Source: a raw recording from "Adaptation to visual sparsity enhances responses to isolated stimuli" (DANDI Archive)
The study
The authors use two-photon imaging of genetically targeted neurons in the motion-vision pathways of living, head-fixed Drosophila to ask how these neurons adapt to stimulus sparsity, that is, whether contrast changes are rare and isolated or dense. The optic lobe is built of repeating columns serving neighbouring points of the visual field, with ON (brightening) and OFF (darkening) pathways.

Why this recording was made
It is one of many across cell types and flies, not chosen for what it shows, so it may be uneventful. Mi1 neurons (ON-pathway medulla cells) express jGCaMP7b (genotype +;UASGC7b;R19F01; brighter means more calcium) in a female 2-7 days old. One optic-lobe plane. Top: fluorescence. Bottom: change from each pixel's clip median (grey none, white brighter, black dimmer). The clip is one minute (0 to 59.69 s, 195 frames), from 5.3 min into a 15 min recording; four raw frames averaged per frame, about 0.31 s each at the stated 13 frames/s (the file also carries a conflicting rate of 3). Background subtracted, smoothed. Stimuli and their times are not recorded; scale unknown. Speckle is photon noise; paired black and white edges may be tissue motion, faint stripes stray stimulus light. Bleaching was not corrected.

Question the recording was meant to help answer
How does Mi1 calcium change, where and when, while the fly views light and dark patterns of differing sparsity?

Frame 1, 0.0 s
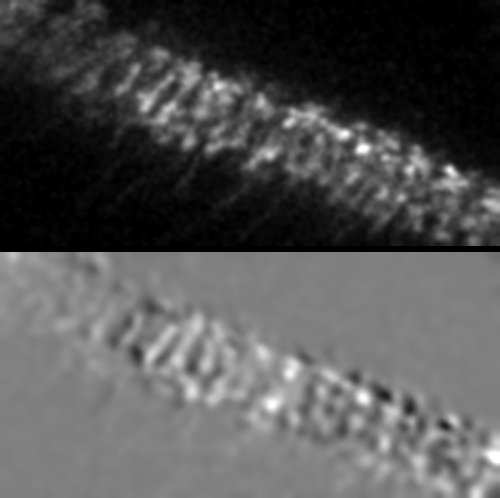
Mi1 neurons form a repeating array across the medulla, about one cell per column, so each reports light from one small patch of visual space. From other work, photoreceptors drive L1, which releases glutamate when its patch darkens; Mi1 instead depolarises when the patch brightens. That sign inversion is shared by several synapses: glutamate-gated (GluClα) and GABA-gated (Rdl) chloride channels both contribute, and ON responses survive loss of GluClα from single cell types (PMC6845231). Mi1 arborises mainly in layers M1, M5 and M9-10, and is probably cholinergic and excitatory onto the direction-selective T4 cells (PMC5435463). Depolarisation opens calcium channels, and jGCaMP7b reports the resulting calcium, smoothing fast events. The experiment asks whether the size of these responses depends on how rare or dense contrast changes are.

Here the labelled arbors pack into a band of slanted, parallel processes with bright varicosities, and faint thin neurites leave one side, either axons linking medulla layers or fibres running to cell bodies; the frame does not settle which layers these are. Baseline brightness mixes resting calcium, indicator level and how much arbor lies in the plane.

Calcium may be modestly above the clip median in the columns at the middle of the band, where elongated processes and a few compact spots are brighter. Farther along, bright and dark edges sit side by side at the band's margin, suggesting the tissue is slightly displaced, so part of this pattern could be movement. One frame cannot separate the two or identify a stimulus response.

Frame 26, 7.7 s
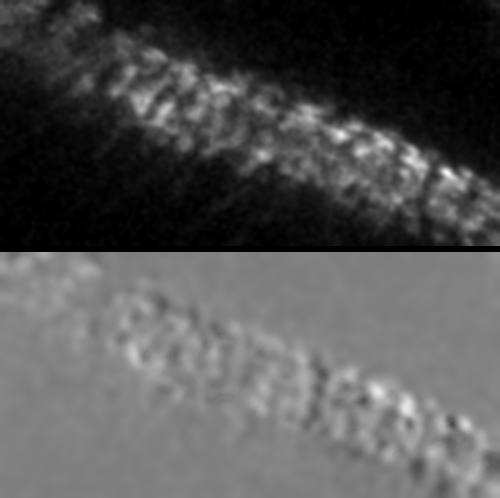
Mi1 calcium probably rises across the whole array early in these 7.7 s, while the medulla also shifts repeatedly. From 1.2 to 2.5 s the band is about 15% above its median and the far-end columns about 15-27%, with few dark edges and the arbors lying close to their usual arrangement. The band falls to about its median by 3.7 s, then returns to 8-13% above it around 5.2 and 6.8 s. Because the signal comes back, bleaching explains the fall poorly, and a signal totalled over the whole band should change little when tissue slides within the plane. Many columns changing together fits a shared light change or shared network input, but that is a guess.

The paired bright and dark margins fade by 1.2 s, then return at 5.2 and 6.5 s in nearly the arrangement seen at the start, including the same bright varicosity. That local pattern is tissue revisiting an earlier position rather than the same columns being activated again. Brain pulsation or the fly's own movements probably cause the displacement.

At 7.7 s the thin neurites nearly vanish and the processes look smeared. The arbors still match their usual arrangement well, so the tissue was probably moving during the exposure; a change of depth is less certain.

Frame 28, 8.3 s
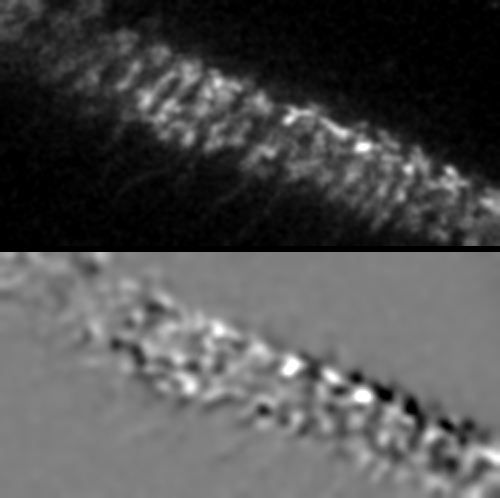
The medulla tissue moves again, and by 8.3 s the imaging plane catches the Mi1 arbors in a clearly different pose. The smearing of 7.7 s deepens at 8.0 s and clears at 8.3 s, when the thin neurites are faintly visible and the slanted processes resolve as separate strands. Movement during the exposure explains that brief loss of the neurites better than any change in the neurites themselves.

Several varicosities along the outer margin, opposite the thin neurites, become strikingly bright, but a row of dark spots forms just outside them, as expected if labelled arbors had moved inward or out of the plane. The brightest varicosity is already there at 8.0 s and mainly becomes sharper and more intense by 8.3 s, so better focus or less motion blur could account for much of its gain. At the opposite end the band's margin moves outward instead, so the tissue probably tilts or deforms rather than sliding as one piece.

The far-end columns drop from about 5% above their median at 7.7 s to 15% below it at 8.3 s, while the rest of the array stays near or slightly above. The new pose coincides with that drop, so it cannot yet be called a calcium fall.

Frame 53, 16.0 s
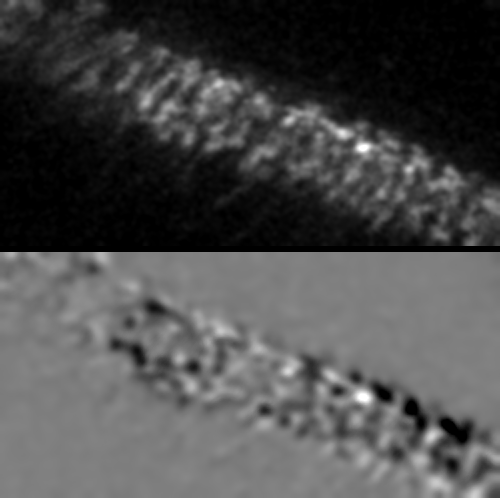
Mi1 calcium probably falls in a small group of far-end columns and stays low through this interval. These columns, already dim in the 8.3 s pose, remain 10-25% below their median from 8.6 to 16.0 s, lowest near 12.3 and 13.8 s. The dimming persists at 10.8, 12.3, 13.5 and 15.1 s, when the arbors match their usual arrangement and neighbouring columns nearer mid-band come close to their median at times. A local loss of Mi1 depolarisation fits, perhaps from darkening in that patch of visual space, although the stimulus is unknown and a lasting local tilt remains possible.

The rest of the array declines more gently. Processes at the opposite end are above their median at 10.8 and 12.3 s, then slightly below it by 13.5 s, and the whole band drops from near its median at 10.8 s to about 10% below it at 16.0 s. At 11.1 s the array is briefly about 10% brighter, but the tissue is moving then, so that rise is weak evidence.

By 16.0 s the tissue has returned close to its 8.3 s position, with similar dark spots outside the margin. In this near-matched pose most arbors are dimmer, so part of the 8.3 s brightness was probably calcium.

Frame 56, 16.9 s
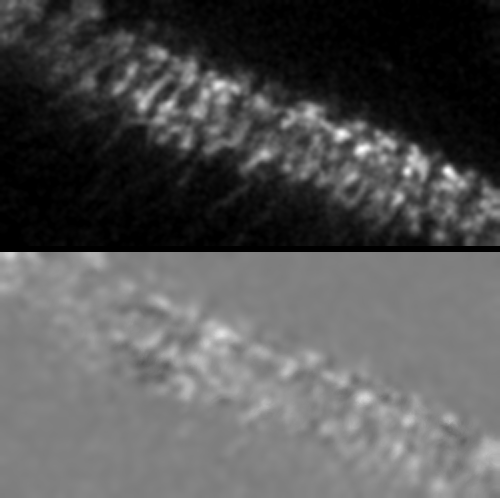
Mi1 calcium probably rises across nearly the whole array at 16.9 s. The signal jumps about 14% between 16.6 and 16.9 s, from one end of the band to the other, while the arbors keep their usual arrangement and sharpness in both frames. The gain scales with how brightly each part is labelled, as indicator signal should and added stray light should not. A broad light increase could depolarise many Mi1 cells together, but that is a guess.

The tissue had settled before this. The dark spots along the outer margin fade first near the brightest varicosity, and by 16.6 s the arbors are nearly back in their usual arrangement. The far-end columns are still about 20% below their median at that moment, then recover fully by 16.9 s. Because they recover without a matching change of pose, their long dimming now looks more like low calcium than displacement. The thin neurites brighten too, which fits calcium in the same cells better than refocusing.

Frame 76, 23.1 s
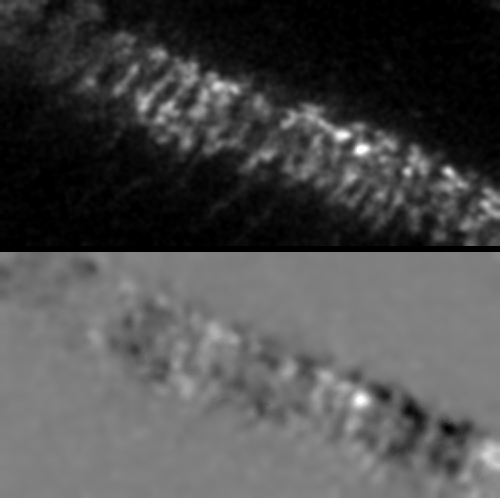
Mi1 calcium probably rises across the whole array twice, briefly, and then falls. The first rise starts at 19.4 s and peaks at 19.7 s, about 20% above its starting level, and reaches every part of the band, including the thin neurites. Most of the array is back near its median by 20.0 s, but the far-end columns are still 14-18% above theirs and 8-9% at 20.3 s. What looks like a local far-end transient at 20.0 s is therefore mostly the slower end of a shared event. The second rise, at 21.2 s, is about 16% and largely gone by 21.8 s. The strands stay sharp and in place at both peaks, so refocusing explains them poorly. Such speed is plausible: jGCaMP7f, a related indicator, halves in about 0.28 s in L2 neurons (PMC10060165). A broad light increase could drive them, but the stimulus is unknown.

The 16.9 s rise has faded by 17.5 s, so it too was brief. At 22.2 s the brightest varicosity sits beside a dark spot, which indicates slight displacement.

From 21.8 s the far-end columns dim, reaching about 20% below their median at 23.1 s with dark patches across much of the band's depth. The rest of the array falls less. Lower calcium in these columns is the likelier cause, though the outer dark spots resemble earlier displaced poses.

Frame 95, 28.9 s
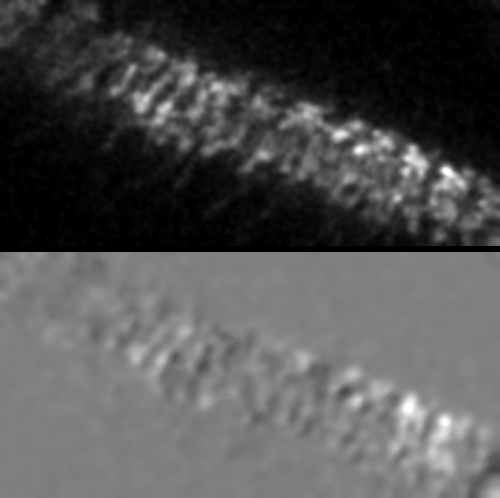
Two neighbouring groups of Mi1 arbors toward the far end very probably undergo a deepening calcium fall and then a rise. They are about 22% below their median at 24.0 s and 25-33% below at 25.2 s, across the band's full depth, with a less affected strip between them and few bright partners. The rest of the array sinks more gently, first in a group between the near end and mid-band and then nearly everywhere, until the whole band is 15% low at 25.5 s. The strands hold their usual arrangement throughout, so displacement or tilt explains this poorly.

At 25.8 s the entire array brightens by about 20% within one 0.3 s frame, and the far-end columns return to or above their median. A smaller shared rise follows at 27.1 s. Many Mi1 cells depolarising together fits these better than refocusing, since the same arbors stay in view.

By 28.3-28.9 s the far-end groups are brightest, 15-18% above their median, while the rest of the array is within a few percent of its own. Darkening, then brightening, in their patches of visual space could reduce and then restore Mi1 depolarisation, but that is a guess without stimulus times.

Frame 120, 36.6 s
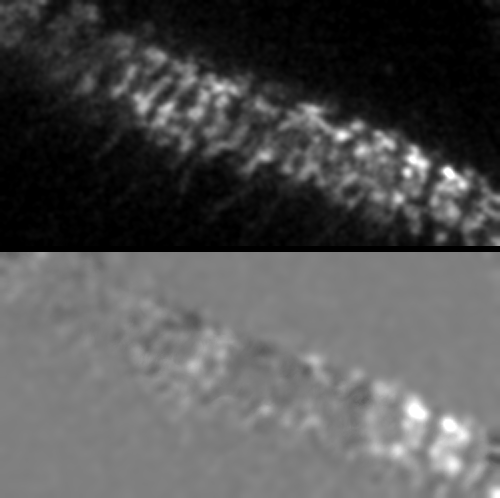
The two neighbouring groups of Mi1 columns toward the far end very probably go through another calcium fall and rise, which strengthens the case for local activity. After a brief array-wide rise at 29.8 s their excess fades, and they lie 10-24% below their median from 31.1 to 32.6 s. They are back slightly above it by 32.9-33.2 s, dip again around 34.2 s, and then climb, the farther group first at 34.5 s and its neighbour by 35.1 s. The peak comes at 36.3 s, about 26-30% above their median, on top of a shared rise of about 13%. At 36.6 s the array has mostly relaxed while these two groups remain about 20% up. The excess fills the arbors from the outer varicosities to the inner side of the band in equal proportion, and the strands hold their usual shape, so displacement explains it poorly. Signal along whole columns is what depolarisation of individual Mi1 cells should give.

Brightening in their patches of visual space, relayed through L1, could drive this, though that remains a guess. Repeated highs and lows could follow a changing stimulus, but do not establish a rhythm.

Between 31.4 and 34.2 s a group near the opposite end of the well-labelled band is instead mildly bright, up to about 10%, while the far end first falls and then recovers. The groups are therefore not driven as one.

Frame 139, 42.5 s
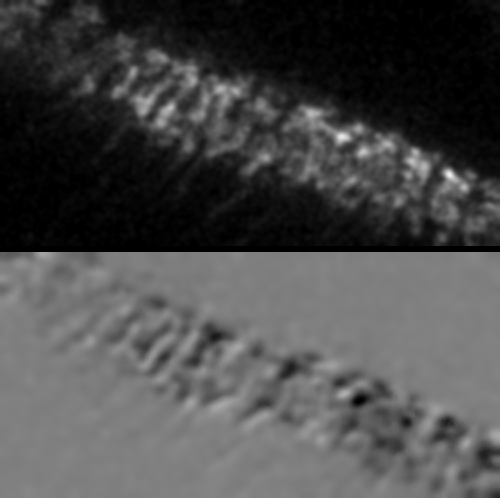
The calcium rise in the two far-end groups of Mi1 columns subsides over about 2 s. They are still roughly 10% or more above their median at 37.5-38.2 s, reach it around 38.5-39.1 s and are slightly below it by 39.4 s. The groups do not fall in step: at 38.5 s the one nearer mid-band is still about 9% up while its neighbour is back at its median. Shared rises earlier in this tissue fell by half in about 0.3 s, so slow release of calcium by the indicator cannot account for most of this decline; depolarisation probably ebbs gradually, or repeats.

A mid-band group dims by about 7-12% from 38.5 to 39.4 s, and at 39.4 s a narrow strip of arbors just mid-band of the far-end groups is dim through most of the band's depth, with few paired edges. The strip largely recovers amid an array-wide rise of about 7% at 40.3-40.6 s, then dims again with its neighbours at 41.5 s. Column-shaped dimming fits locally reduced Mi1 calcium, perhaps from darkening in their patches of visual space, though the stimulus is unknown.

From 40.9 s the whole array also declines, to about 12% below its median at 42.5 s. Paired edges then show a slight shift, but a fall that is gradual and band-wide is probably mostly lower calcium.

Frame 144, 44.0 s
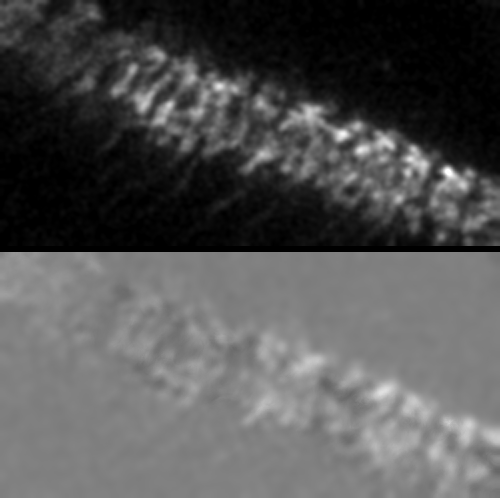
Mi1 calcium probably rises across the array from its low at 42.5 s, first in the far-end columns. The paired edges weaken by 42.8 s, and at 43.1 s one group of columns has bright outer varicosities and is about 11% above its median, while the group next to it, farther along, is still clearly dim. That second group turns bright by 43.4 s. Such a local reversal fits Mi1 depolarisation, and jGCaMP7b can brighten this fast, but at 43.4 s the bright outer margin has darker tissue just inside it, so an outward shift contributes. By 43.7 and 44.0 s the excess reaches deeper into the arbors with few dark partners, which favours calcium.

Toward the opposite end, a compact cluster of arbors is dim at 43.7 s without bright partners, then recovers by 44.0 s as brightening spreads along most of the array. The whole band has by then gone from about 12% below its median to 8% above it in 1.5 s. Movement within the plane should not change that total much, so the 42.5 s dimming was probably mainly low calcium, with displacement adding the paired edges. Opposite light changes in different patches of visual space, followed by a broader one, could cause this sequence, but the stimulus is unknown.

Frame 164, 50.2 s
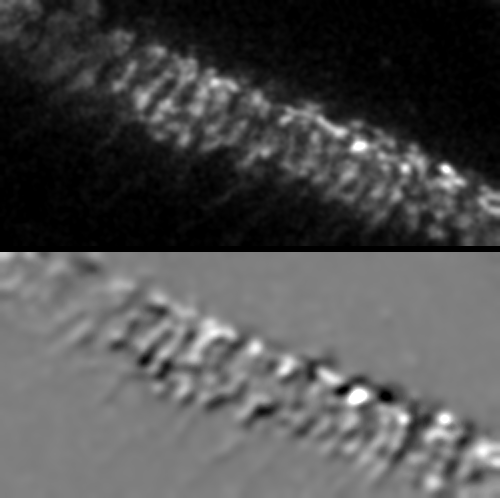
Mi1 calcium probably rises across the whole array three times here. The first rise peaks at 44.3 s, about 15% above the median and 19-24% in the far-end columns, and is gone by 44.9 s. The second, about 10%, is at 45.8-46.2 s. Both occur while the arbors lie in their usual arrangement. The third, about 13% at 48.3-48.6 s, comes while the tissue is moving and blurred, so it is less secure.

Between the first two, at 44.9 s, a narrow strip beside the far-end columns is dim from its outer varicosity inward, as is a compact cluster toward the opposite end. Both recover by 46.2 s. Dimming along a column fits reduced Mi1 depolarisation, perhaps from local darkening, though the stimulus is unknown.

After a quiet half-minute, the medulla begins swinging back and forth again at 47.1 s: the site of the brightest varicosity is dark at 47.1 s, intensely bright at 48.0 s, near its median at 49.2 s and bright again at 50.2 s. The bright and dark margins of 48.0 s return almost unchanged at 50.2 s, so the tissue has probably revisited one pose, and this varicosity's flare is not evidence of activity. At 49.2 s, a mid-band group is about 10% dim across much of its depth with few bright partners and little change of pose, so a local calcium fall is likely there.

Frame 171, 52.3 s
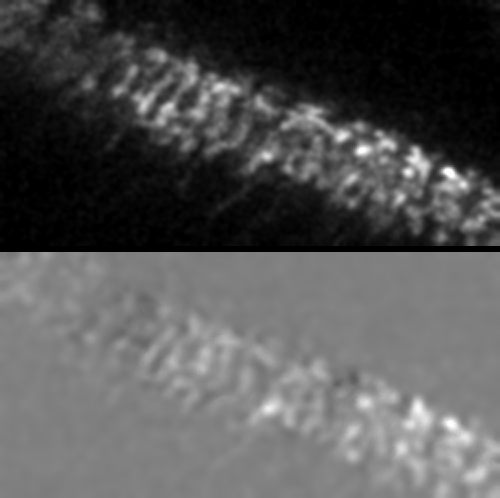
Mi1 calcium probably rises across the array twice in quick succession, and lingers longest in the far-end columns. At 50.8 s, with few paired edges, most of the array is slightly below its median. By 51.4 s all parts of the band have brightened together, by roughly 10%, with the arbors in their usual arrangement. At 52.0 s most of the array is back at or just below its median, but the far-end columns stay about 7-8% above theirs. A second rise then takes the band about 10% above its median at 52.3 s, and the far-end columns 16-19%, from outer varicosities to inner arbors.

Meanwhile the medulla swings one way at 51.1 s, when the brightest varicosity's site goes dark, and back by 51.7 s to nearly its 50.2 s pose. In that near-matched pose the array is about 11% brighter than before, so movement alone explains the rise poorly.

The mixed or dim opposite end at 52.0 s reflects its faster decline from the first rise, so the far end does not clearly lead. Broad brightening of the scene could depolarise many Mi1 cells, but that is a guess. One thin neurite also brightens slightly, which could be axonal calcium or better focus.

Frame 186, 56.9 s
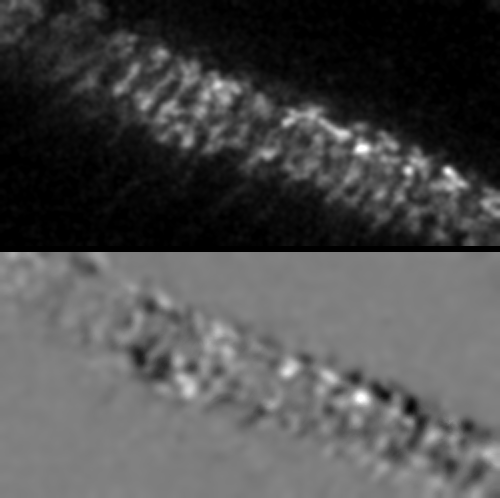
Mi1 calcium probably keeps rising and falling, partly across the array and partly column by column, while the medulla swings back and forth. Array-wide rises of about 8-11% come at 52.6, 53.5, 54.8 and 56.0 s; those at 52.6, 54.8 and 56.0 s occur with the arbors close to their usual arrangement, whereas the tissue is moving at 53.5 s.

The far-end groups do not share these equally. At 52.6 s the group nearer mid-band is up about 25%, but at 54.8 s its neighbour is stronger, about 23% up with one outer varicosity especially bright. By 55.4 s that varicosity has weakened and the group nearer mid-band is slightly below its median through much of its depth, while arbors toward the opposite end stay mildly bright. Such a local drop fits reduced Mi1 depolarisation, perhaps from darkening in that patch of visual space, though the stimulus is unknown. Far-end arbors brighten deeply again at 56.0 s, when dark margins show a shift that may exaggerate the pattern.

At 56.9 s the medulla nearly revisits its 53.8 s pose, with similar dark spots outside the margin, yet the array is about 8% dimmer and the far end more so. Lower calcium could explain this, but the thin neurites have also faded, so a depth change probably contributes.

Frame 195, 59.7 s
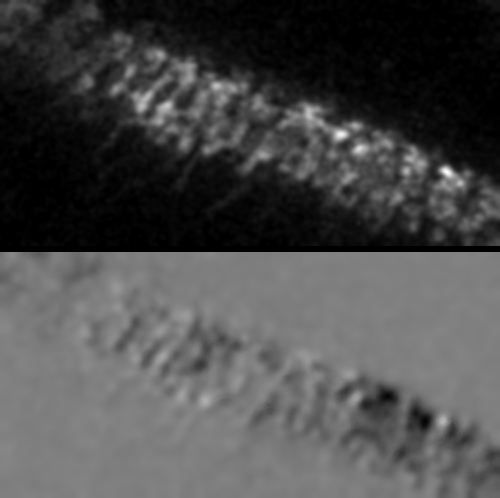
Mi1 calcium probably falls again as the clip ends, most in the far-end columns. The medulla first settles: by 57.2 s most paired edges are gone, the array is near its median and one far-end outer varicosity is strongly bright. That excess is lost by 57.8 s. Far-end columns dim from 58.2 s, by about 12-20%, and stay low, unevenly, through 59.1 s; the group nearer mid-band falls later than its neighbour. At 59.7 s two groups are clearly dark from the outer varicosities inward, about 15-20% below their median, with a less affected strip between them. The set is shifted toward mid-band compared with the pair dark at 24.0 s. The whole array drifts down with them, to about 11% below its median.

The dark areas have few bright partners and the thin neurites are sharp, so a general loss of focus explains the fall poorly. Bleaching would not be so local, and the array has recovered from similar lows before. Reduced Mi1 depolarisation, perhaps from local darkening, fits better, but the stimulus is unknown. Fine paired stripes elsewhere show a slight shift that may exaggerate it.

The quick recovery at 57.2 s came with a return from a displaced pose, so how much of the 56.9 s dimming was lower calcium is unclear.

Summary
Mi1 neurons repeat column by column across the medulla. From other work, brightening reaches them through L1 with a sign inversion shared by glutamate- and GABA-gated channels (PMC6845231), so they depolarise, calcium enters, and they probably excite T4.

Here calcium probably changed on two scales. Many columns rose together, by about 10-20% within one or two 0.3 s frames, often halving in the next: clearest at 16.9, 19.7, 21.2, 25.8, 44.3, 45.8-46.2 and 54.8 s. The array also sank slowly, lowest at 25.5 and 42.5 s. Far-end columns varied about twice as much as the rest. They were low from about 8.3 to 16.6 s and at 22-25.5 s (by up to a third), high at 28.3-28.9 s, low at 31.1-32.6 s, high at 34.5-38.2 s (peak about 30% at 36.3 s), and low again at 58.2-59.7 s. Smaller local dimming appeared elsewhere, as in mid-band at 38.5-39.4 and 49.2 s.

The medulla was restless until about 16.6 s and again at 47-57 s, revisiting one kind of displaced pose every 1-3 s. Between these spells it was nearly still, so changes then are the safest to read.

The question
The movie answers this partly for where and when, and not at all for sparsity. Mi1 calcium probably changed both array-wide, in under a second, and in far-end groups of columns, over one to several seconds. The best evidence is 19.7 and 25.8 s, when the whole band brightens with strands sharp and in place, and 24-25.5 and 36.3-36.6 s, when far-end arbors dim or brighten through their full depth. At 8.3, 16.0 and 50.2 s, paired bright and dark edges show mainly displacement.

Shared and local changes fit broad and local light changes, but without stimulus times I cannot link any rise to brightening, tell evoked from spontaneous activity, or compare sparse with dense contrast. The rises show no reliable rhythm. Nothing here demonstrates adaptation.

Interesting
1. Shared rises reached the far end most strongly and lingered there (19.7-20.3, 52.0 s), and neighbouring far-end groups changed out of step (38.5, 43.1-43.4, 54.8 s). These columns may view a richer part of the stimulus, or lateral inhibition may sharpen differences. I am fairly sure of both scales of activity, but unsure of the cause. Stimulus-aligned averages and receptive-field mapping, then silencing candidate inhibitory inputs, would test this.

2. Far-end changes look strongest at the outer varicosities, but as a fraction of baseline they are about equal from the outer margin (opposite the thin neurites) to the inner one: 28-30% at 36.3 s. Brighter baseline, not local concentration of calcium channels, is therefore enough to explain the look. Confidence is moderate, because the layers are unknown. Imaging identified layers, with a calcium-insensitive marker, would settle it.

3. The tissue returned to similar displaced poses (8.3 and 16.0 s; 48.0 and 50.2 s). Muscle contractions or gut movements might push the brain. Flies also move their retinas spontaneously, which shifts receptive fields (PMC10103069), so some calcium changes could follow eye movement rather than the screen. I am confident of the movement, not its source. Filming the fly and its pseudopupil, and imaging a static marker in a second channel, would test this.

